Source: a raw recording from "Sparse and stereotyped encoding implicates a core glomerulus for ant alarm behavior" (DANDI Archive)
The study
The authors image odour-evoked calcium signals in the antennal lobe, the brain's first smell centre, of living clonal raider ants (Ooceraea biroi). They ask how alarm pheromones are represented across its glomeruli and how alike this is between individuals; general odorants and paraffin oil (negative control) were also given.

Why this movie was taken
It is one recording of many, from the general odorant set. A 60-day-old worker (clonal line B; ie1-DsRed, ObirOrco-QF2, 15xQUAS-GCaMP6s) received 48% isopropanol from 2.3 to 7.3 s. GCaMP6s in olfactory sensory neuron axons brightens as calcium rises. Right antennal lobe; up is lateral, right is anterior, though the picture may be rotated or mirrored. Left panel: fluorescence, dim planes brightened. Right panel: largest dF/F among planes against the first two volumes, black (0% or less) to white (+180%); falls are not shown. Each frame is a maximum projection of 8 of 33 planes (35-140 µm deep, 15 µm apart), so depths overlap. 40 volumes, about 1.2 s apart, 0-47.18 s; 0.385 µm per pixel. Sideways movement was corrected per plane; bleaching was not. Movement or depth drift can cause speckle, patches or bright edges at right.

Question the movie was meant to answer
Does fluorescence in the antennal lobe change around the isopropanol stimulus and, if so, where, when and for how long?

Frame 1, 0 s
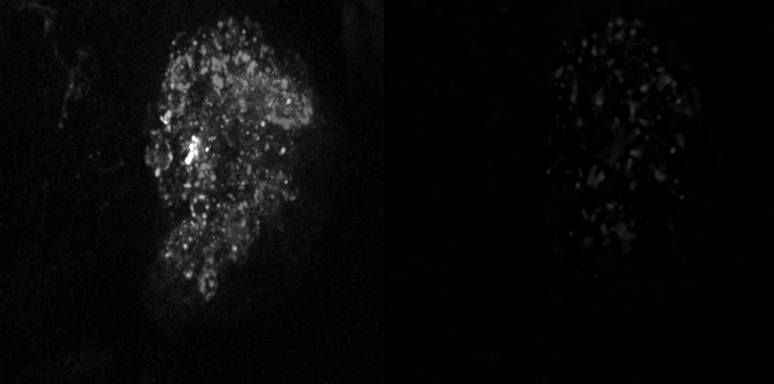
The antennal lobe of this living clonal raider ant is at rest, about two seconds before isopropanol arrives. Olfactory sensory neurons in the antenna send axons here, and in insects generally, axons sharing a receptor converge on the same glomerulus, where they synapse with projection neurons and local interneurons. Odorant receptors work with the co-receptor Orco as cation channels. When odour opens them, the neurons spike and calcium enters their terminals, which GCaMP6s reports. Because Orco drives the sensor, the signal is presynaptic input rather than the lobe's output. The experiment asks which glomeruli a general odorant recruits, and for how long.

The axon terminals already glow with resting GCaMP6s fluorescence, packing an elongated lobe with puncta and some ring-like profiles, probably glomeruli whose terminals are densest at the rim. The brightest cluster, near one edge, may reflect dense terminals, high sensor expression or high resting calcium; brightness alone cannot separate these. A thin, sparse process outside the lobe is probably a labelled neurite, its identity unclear.

The faint scattered dF/F specks mark no odour response: this volume is half of its own baseline, so noise, slight movement or spontaneous activity could produce them.

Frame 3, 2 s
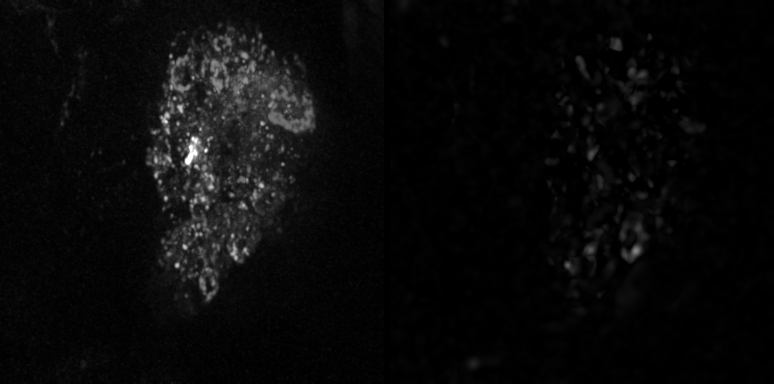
The isopropanol has only just been switched on, and the olfactory sensory neurons show no convincing response yet. At about 2.4 s this volume begins roughly a tenth of a second after nominal onset, leaving little time for vapour to reach the antenna, open Orco-containing channels and raise calcium in the axon terminals. Mean GCaMP6s fluorescence across the lobe is, if anything, 2-3% lower than before.

The main event is movement, and it came before the odour. Between 0 and 1 s the lobe shifted in depth: the large glomerulus at the edge gained a clear rim and a crescent of terminals entered the narrower part. The dF/F baseline therefore blends two positions. The strongest new signal, a ring of modest dF/F in the narrower part, lies on that same crescent, which was missing at 0 s, visible at 1 s and clearer now. Early calcium entry into one glomerulus could add to it, but a rise that started as anatomy appearing before the odour is better explained by displacement. A true response should grow during the odour in places where the anatomy has not changed.

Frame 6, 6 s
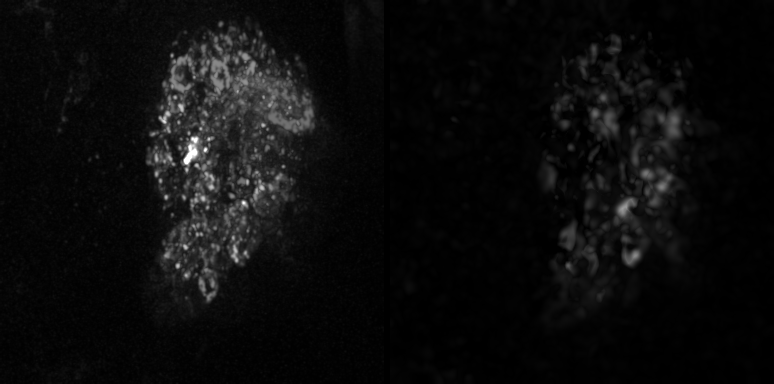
The olfactory sensory axons are probably responding to isopropanol. By 5 s, 2.5 s after nominal onset, mean GCaMP6s fluorescence across the lobe is about 5% above its level just before the odour, and at 6 s about 12% above it, in the broad, middle and narrow parts alike. Broader dF/F patches rise together, mainly along the lobe's side opposite the brightest terminals, in the middle and where the lobe narrows; the patch along the edge climbs from about 13 to 46%. Calcium entering the terminals of several glomeruli would do this. The lag probably combines odour delivery, receptor activation and GCaMP6s rise time.

A tissue shift is a weaker explanation here, because the anatomy at 6 s closely matches that at 1 s: the edge glomerulus keeps its rim and the broad-end rings stay in place. The ring noted earlier, now mainly a bright arc, grew modestly until 5 s and no further, and it lies on terminals that entered view before the odour, so it still looks like displacement. In 60-day-old workers 48% isopropanol evokes far weaker lobe-wide responses than in young ones (PMC11265976), so a small, patchy rise is plausible. Whether the patches hold and then decay is the better test.

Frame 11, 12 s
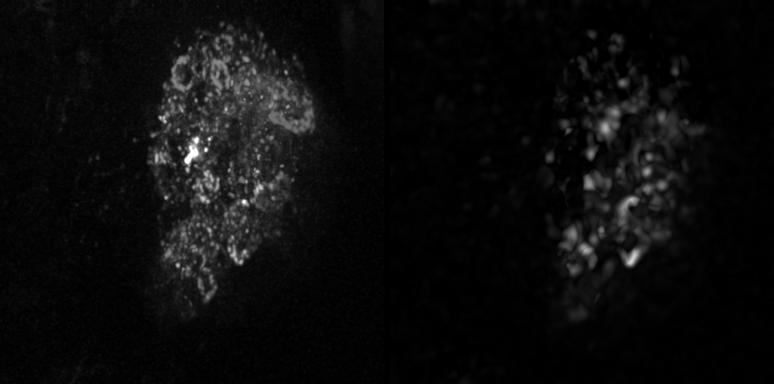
Isopropanol ended at 7.3 s, yet nearly 5 s later the olfactory sensory axons have only partly returned to rest. Mean GCaMP6s fluorescence across the lobe falls slowly from its 6 s peak to about 3% above the pre-odour level at 12 s. The broader dF/F patches hold their positions while the glomerular outlines stay almost unchanged from 6 to 11 s, which favours calcium over movement. They differ in time. The patch along the edge opposite the brightest terminals peaks near 53% around odour offset and is about 31% by 12 s, as expected if calcium entered those terminals and is being cleared. A more central patch brightens after offset and stays up. Lingering vapour or prolonged receptor activity could sustain it, but slow depth drift could add to it.

The arc in the narrower part of the lobe roughly doubles and halves between successive volumes, too erratically for a sustained odour response, so tissue movement remains its likelier cause. At 12 s many small spots appear at once, glomerular rims sharpen and a ring-like cluster appears below the brightest terminals in the resting GCaMP6s, indicating a shift on top of the response. A weak odour response is likely, though movement blurs its extent.

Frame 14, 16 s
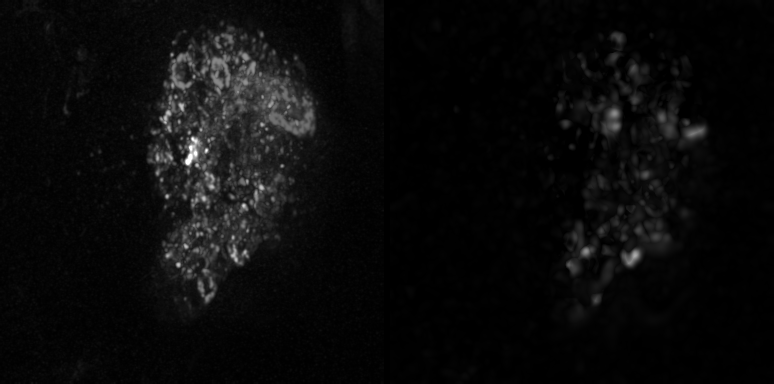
About eight to nine seconds after isopropanol ended, the olfactory sensory axons show a slow decline under strong tissue movement. Many dF/F spots weaken at 13 s, return in almost the same pattern at 15 s and weaken again by 16 s. The glomerular outlines at 15 s match those at 12 s closely, so shape-for-shape reappearance is best explained by the tissue rocking between two depths. A hook-shaped rise in the middle of the lobe collapses at 16 s, while the arc in the narrower part only dims. The process outside the lobe also reappears at 16 s, supporting a shift.

Underneath this rocking, the patch along the edge opposite the brightest terminals stays near 27-32%, about half its peak, and the lobe as a whole remains about 3% brighter than before the odour. That steadiness fits calcium still clearing, perhaps with residual vapour; GCaMP6s decay alone should not last this long.

A short bar lights up at 15 s and persists at 16 s, but it lies on the outer rim of the large glomerulus at the lobe's edge, where slight displacement would give a false rise. The central patch also outlasts the change, although it alters shape.

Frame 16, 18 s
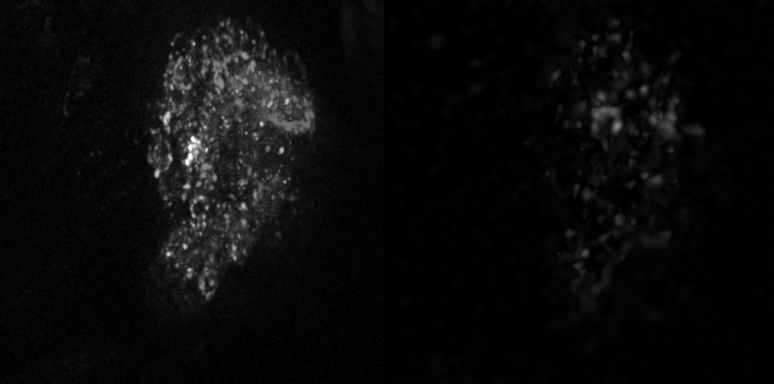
The tissue shifts again about 11 s after isopropanol ended, returning close to where it lay at 0 s, and the olfactory sensory axons give no new calcium response. Between 17 and 18 s, two ring-shaped glomeruli at the broad end lose their clean resting GCaMP6s outlines, while others sharpen beside the brightest terminals and toward the narrower part. dF/F fades through the narrower part at the same moment, and the arc there, still distinct at 17 s, collapses. This points to different tissue entering the planes rather than many terminals clearing calcium together. The bar on the edge glomerulus's rim almost vanishes at 17 s and returns faint and broader at 18 s, too erratic for GCaMP6s decay.

The patch beside the large glomerulus behaves differently: it stays near 33% on both sides of the shift. Calcium persisting in those terminals after the odour explains this better than displacement would. The central patch also survives, but it opens from paired spots into a horseshoe, perhaps a glomerular rim, so its changing shape favours displacement for part of its signal.

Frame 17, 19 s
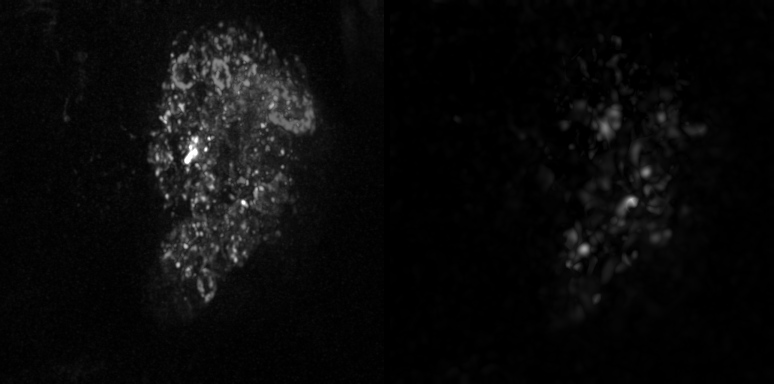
The antennal lobe appears to rock back toward an earlier depth, nearly 12 s after isopropanol ended, so the olfactory sensory axons still show no clear new odour response. Two ring-shaped glomeruli at the broad end regain the resting GCaMP6s outlines they lost at 18 s, a small ring toward the narrower part disappears, and the process outside the lobe sharpens. The brightest terminals also condense and brighten with almost no positive dF/F, as expected if they are returning to their baseline view rather than gaining calcium.

An arc lights up again where the lobe narrows, over a newly bright spot in the fluorescence. A brief calcium burst in a few terminals could do this, but its return with the glomerular outlines favours displacement. The central horseshoe closes into a compact patch, which weakens my suggestion of a glomerular rim. Its persistence near the same place still leaves local, sustained calcium possible, while the patch beside the large glomerulus fades.

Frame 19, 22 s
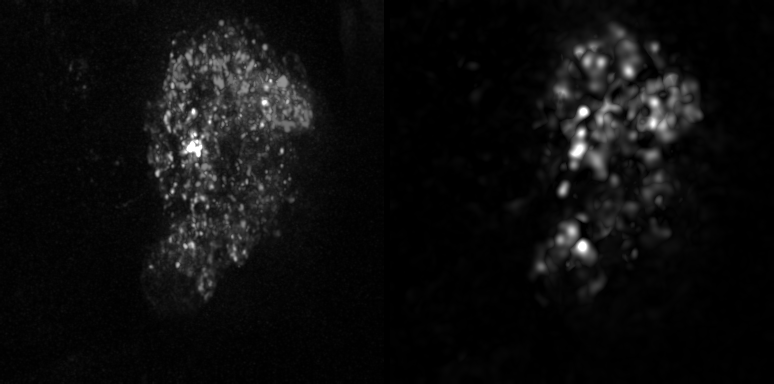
The antennal lobe makes its largest displacement so far, about 14.5 s after isopropanol ended, and this probably accounts for the sudden dF/F burst across it. At 21 s the olfactory sensory axons were quiet and the arc had nearly gone. One volume later, two ring-shaped glomeruli at the broad end lose their resting GCaMP6s outlines, the large edge glomerulus changes from a rim to a coarse filled patch, a faint rounded profile becomes clearer at the narrow tip, and the process outside the lobe disappears.

The strongest rises form a row beside the brightest terminals, whose cluster also changes shape, so a slight shift could create large false increases there. A burst of spontaneous calcium entry across many glomeruli could also raise dF/F, but would not by itself rearrange their anatomy. The central patch reopened into a horseshoe at 21 s, partly reviving the rim idea, before the burst obscured it.

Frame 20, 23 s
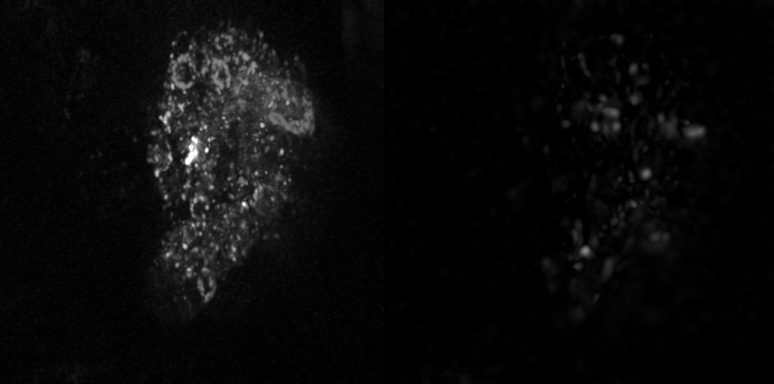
The antennal lobe springs back toward its earlier depth within one volume, about 16 s after isopropanol ended, and the dF/F burst collapses with it. Two ring-shaped glomeruli at the broad end regain their resting GCaMP6s outlines, the large edge glomerulus recovers its rim, and the faint rounded profile at the narrow tip disappears. The intense row beside the brightest terminals falls to almost nothing in about 1.2 s. Calcium cleared from olfactory sensory terminals would probably leave a slower GCaMP6s tail, and would not restore anatomy, so this strengthens displacement as the cause of the burst.

A few weak rises remain. The central patch is now a small group of spots near its old position, and the bar reappears on the edge glomerulus's rim, where misalignment is likeliest. Sustained calcium in the central terminals is still possible, but those spots could equally be a lasting offset from the baseline depth.

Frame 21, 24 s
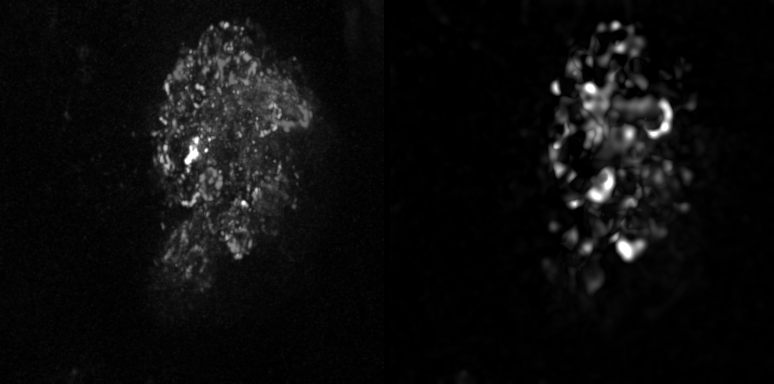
The antennal lobe is displaced again within one volume, about 17 s after isopropanol ended, and this probably produces the new dF/F burst. The view is not the one seen at 22 s: here the small ring and much of the narrow tip vanish and mean fluorescence falls by about 5%, so the tissue has probably moved a different way. The two ring-shaped glomeruli at the broad end lose their outlines in the resting GCaMP6s. A rounded glomerulus-like profile appears beyond the brightest terminals, with another cluster nearer the narrow part. Two of the strongest rises lie on these newly visible profiles, as expected if different axon terminals have entered the sampled planes.

On the large edge glomerulus, the bar on the outer rim vanishes and a bright crescent appears farther inward, tracking a rim that has moved or changed depth. Delayed or spontaneous calcium entry could add to the rises, but would not replace the anatomy. Two such jumps in three volumes suggest movement by the ant, perhaps muscular or haemolymph pumping. The central patch merges into a broader irregular area, so it cannot be judged here.

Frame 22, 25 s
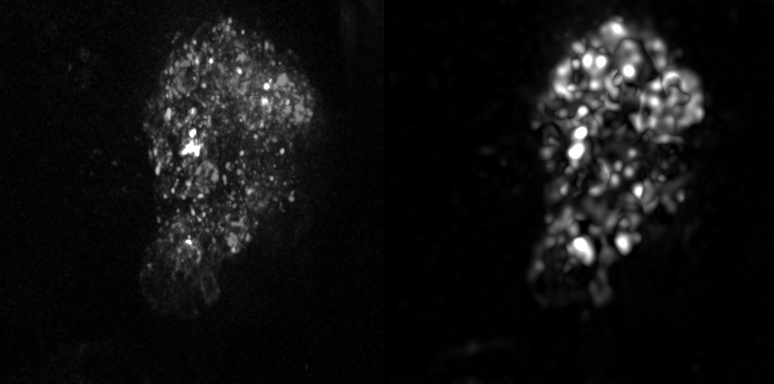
The antennal lobe does not settle at its baseline depth but swings to another position, about 18 s after isopropanol ended, so dF/F now covers most of it without good evidence of odour-driven calcium. The new view differs almost completely from the one at 24 s and is closer to that of 22 s, so the tissue has probably crossed its resting depth and travelled farther the other way. Two large, faint rounded profiles, probably glomeruli, emerge at the narrow tip, where the 22 s jump gave only a hint of one. The large edge glomerulus changes from a partial rim to a coarse, filled mass of terminals, and its dF/F crescent is replaced by rises across the whole profile. Faint dF/F even appears beyond the lobe's tip.

The brightest terminals break into a new arrangement, with intense rises beside them, as expected if dense axons cross voxels that were dim at baseline. A lobe-wide calcium surge, perhaps tied to the ant's movement, could add to this but would not reveal new anatomy. The central area is now mostly dark, so its earlier persistence cannot be tested here.

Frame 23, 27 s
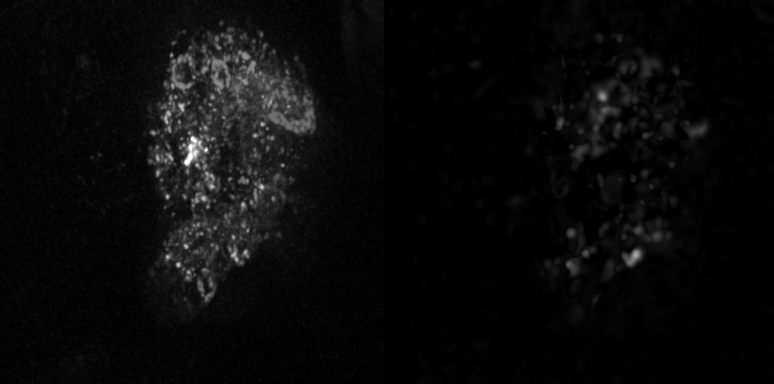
The antennal lobe returns close to its baseline depth within one volume, about 19 s after isopropanol ended, and the lobe-wide dF/F collapses with it. The two ring-shaped glomeruli at the broad end and the small ring near the narrow tip regain their resting GCaMP6s outlines, the large edge glomerulus recovers its rim, and the big faint profiles at the tip vanish. GCaMP6s usually needs longer than about 1.2 s to fall from so strong a rise, and falling calcium would not restore anatomy, so this supports movement as the cause of the 24-25 s burst.

The olfactory sensory axons keep only weak rises: an irregular group between the broad-end rings and the brightest terminals, a bar on the edge glomerulus's outer rim, and a compact spot where the lobe narrows. The last two sit where earlier returns also left rises, so incomplete realignment probably explains them. The irregular group could hide a little sustained calcium, but nothing ties it to the odour.

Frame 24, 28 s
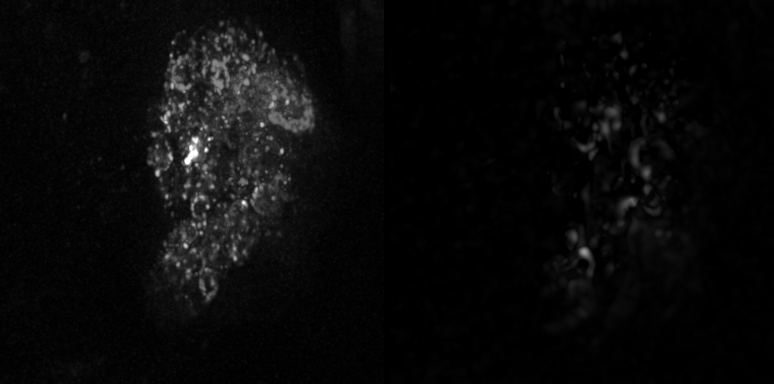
The antennal lobe shifts only slightly, about 20.5 s after isopropanol ended, and the olfactory sensory axons show no clear new calcium response. The two ring-shaped glomeruli at the broad end largely keep their resting GCaMP6s outlines, while the ring beside the brightest terminals and a small one toward the narrower part become clearer. The whole view is closest to those of 19 and 23 s, so the tissue is probably resting near a depth it has used before. The ring beside the brightest terminals has almost no positive dF/F, so its outline does not require added calcium.

The remaining rises are rearranged rather than simply fading. The bar on the edge glomerulus and the compact spot where the lobe narrows both vanish within one volume, while thin arcs appear in the middle and narrower parts. Paired losses and curved gains fit displaced glomerular rims better than calcium clearing. The patch beside the edge glomerulus, the clearest one during and after the odour, is now only about 4%. The irregular group near the brightest terminals stays roughly in place but contracts and changes shape, and a lasting offset could explain it.

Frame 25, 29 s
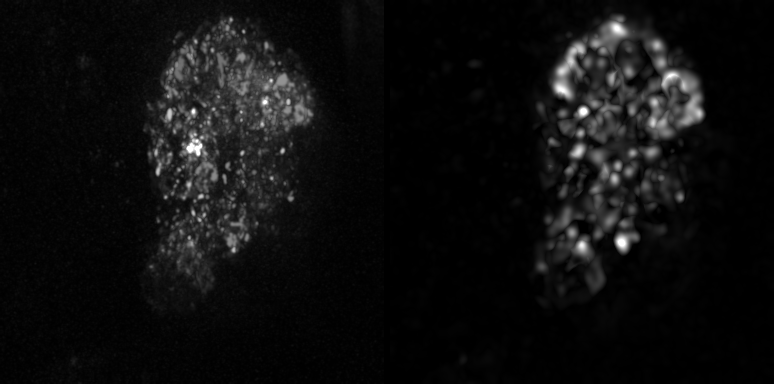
The antennal lobe jumps back toward the displaced position of 25 s within one volume, about 22 s after isopropanol ended, and this probably accounts for the new lobe-wide dF/F. In the resting GCaMP6s, the ring-shaped glomeruli at the broad end, the ring beside the brightest terminals and the small one near the narrow tip all lose their outlines. A large, faint rounded profile returns at the tip, outlined by a rim of dF/F, and the edge glomerulus again becomes a coarse, filled mass.

That glomerulus repeats its 25 s pattern, a bright upper curve with rises across the profile, and not the inner crescent of 24 s, so the tissue has gone the same way as at 22 and 25 s. Strong rises also trace the lobe's outer border at the broad end, where axon terminals moving into dim voxels would give false gains. A calcium surge accompanying movement could contribute, but the same pattern returning with the same anatomy, at an irregular interval, has no evident link to the odour. The irregular group near the brightest terminals is lost among the rises and cannot be judged.

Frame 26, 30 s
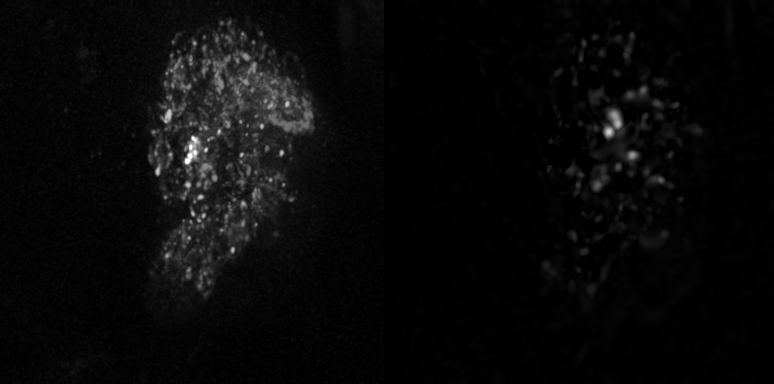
The antennal lobe moves back most of the way within one volume, about 23 s after isopropanol ended, and the lobe-wide dF/F collapses with it. In the resting GCaMP6s, the edge glomerulus regains its rim, the ring beside the brightest terminals reappears and the large faint profile at the tip mostly vanishes. The ring-shaped glomeruli at the broad end are not cleanly restored. The view is closest to those of 0 and 18 s, so the tissue has probably stopped at that side of its usual range. The collapse is again faster than GCaMP6s usually decays from such strong rises.

The olfactory sensory axons keep a few compact rises between the broad end and the brightest terminals, near the earlier irregular group. The strongest, an elongated spot beside a round one, stand out more than that place did during the jump, so they are not simply its fading remainder. Sustained calcium in a few terminals is possible, but reappearance on return fits a recurring depth offset better, and nothing ties it to the odour.

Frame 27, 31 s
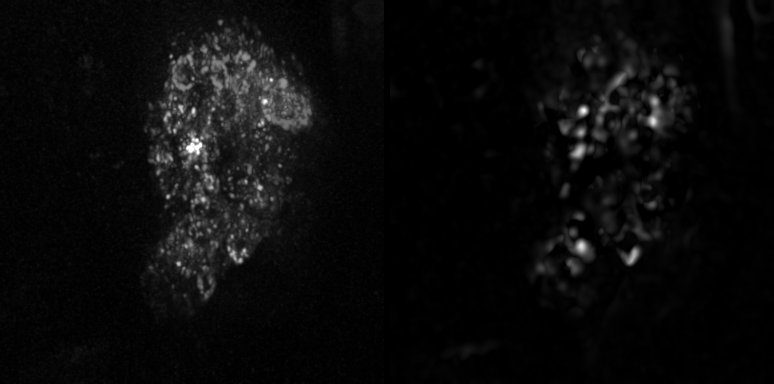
The antennal lobe moves again within one volume, about 24 s after isopropanol ended, and the olfactory sensory axons' dF/F is redistributed rather than simply raised. In the resting GCaMP6s, a ring-shaped glomerulus sharpens at the broad end, the ring beside the brightest terminals breaks up, and the edge glomerulus changes from a partial rim to a fuller, rounded profile. The whole view resembles the jump of 22 s more than any other so far. A bright spot appears on that glomerulus's inner border, and a V-shaped rise where the lobe narrows overlies a newly visible crescent of terminals. Both fit anatomy entering or crossing the sampled planes.

The elongated and round spots of 30 s vanish, which weakens the case for sustained calcium there. New compact rises line up beside the brightest terminals, as they did at 22 s. A dF/F streak also appears well outside the lobe, along a faint stripe that was there before and does not brighten noticeably in the resting image, favouring movement over calcium. Brief calcium entry into a few terminals remains possible, but nothing links it to the odour.

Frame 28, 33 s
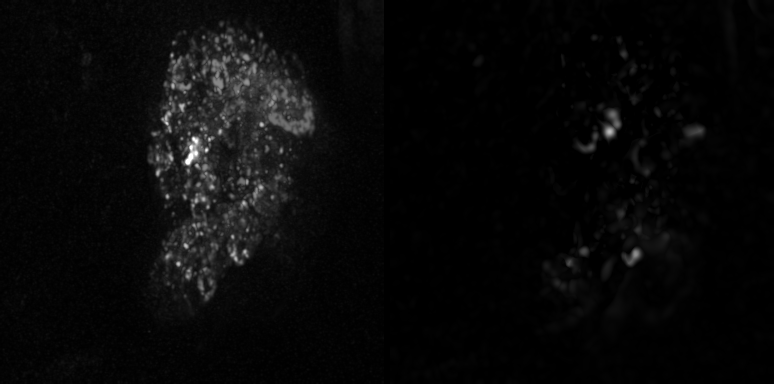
The antennal lobe moves again within one volume, about 25 s after isopropanol ended, and most of the dF/F across the olfactory sensory axons disappears with it. In the resting GCaMP6s, the edge glomerulus changes from a rounded profile to one with a bright outer crescent, the ring beside the brightest terminals comes back, and those terminals reshape from a compact cluster into their usual elongated one. The view is close to those of 23 and 28 s, so the lobe is back near its usual depth. The dF/F streak outside the lobe also fades.

The bar returns on the edge glomerulus's outer rim, at the end of that crescent, as expected from a small remaining misalignment. Paired spots and a curved arc appear beside the brightest terminals, where spots stood at 30 s and were gone at 31 s; a revisited position explains that better than sustained calcium. The V-shaped rise where the lobe narrows persists, though weaker, together with its crescent of terminals, so lasting local displacement probably explains it. Local calcium entry cannot be excluded, but nothing ties it to the odour.

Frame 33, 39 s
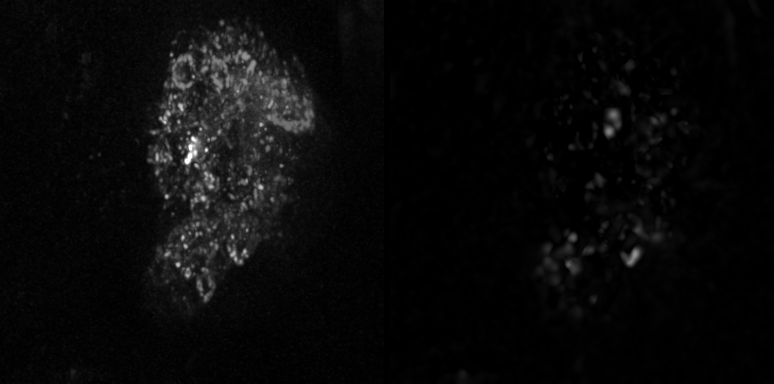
The antennal lobe is steadier now, with no large excursion from 33 to 39 s, about 26 to 32 s after isopropanol ended, and the olfactory sensory axons show no lobe-wide calcium change. Small rocking continues: the bar on the edge glomerulus's rim comes and goes, and the ring-shaped glomeruli at the broad end sharpen by 39 s.

The paired spots between the broad end and the brightest terminals stay in place throughout, merging only briefly at 34 s, so the "coming and going" I cited at 33 s no longer describes them. Tonic calcium in a few terminals could hold them up, but a lasting depth offset is as likely, because they show no steady decay and the neighbouring arc largely breaks up by 39 s. The V-shaped rise where the lobe narrows did not simply persist. It vanishes at 34-35 s and returns at 36 s, along with its crescent of terminals in the resting GCaMP6s, which strengthens displacement there. Neither pattern shows an odour-locked time course.

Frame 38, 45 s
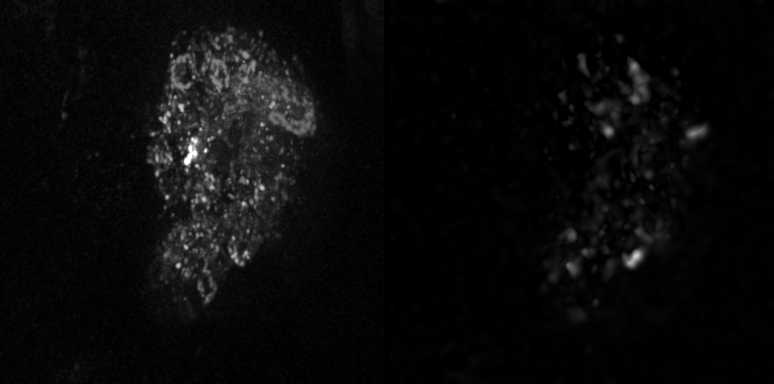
The antennal lobe shifts briefly at 40 s, then settles into a slightly offset position, and about 38 s after isopropanol ended the olfactory sensory axons still show no odour-linked calcium change. At 40 s the V-shaped rise where the lobe narrows vanishes, while a dF/F spot nearer the tip overlies newly bright terminals in the resting GCaMP6s. One volume later that spot has gone and the V is back, as expected if terminals passed through the sampled planes.

From 41 s the bar on the edge glomerulus's outer rim builds and stays through 45 s as the process outside the lobe sharpens, favouring a held displacement. A patch at the broad end also grows over several volumes. Slow spontaneous calcium entry could do this, but so could drift beside those ring-shaped glomeruli. The paired spots separate in behaviour: the upper one breaks into an irregular patch from 40 s, while the lower persists and dims only at 45 s. Tonic calcium remains possible in the lower spot alone, with no timing that ties it to the odour.

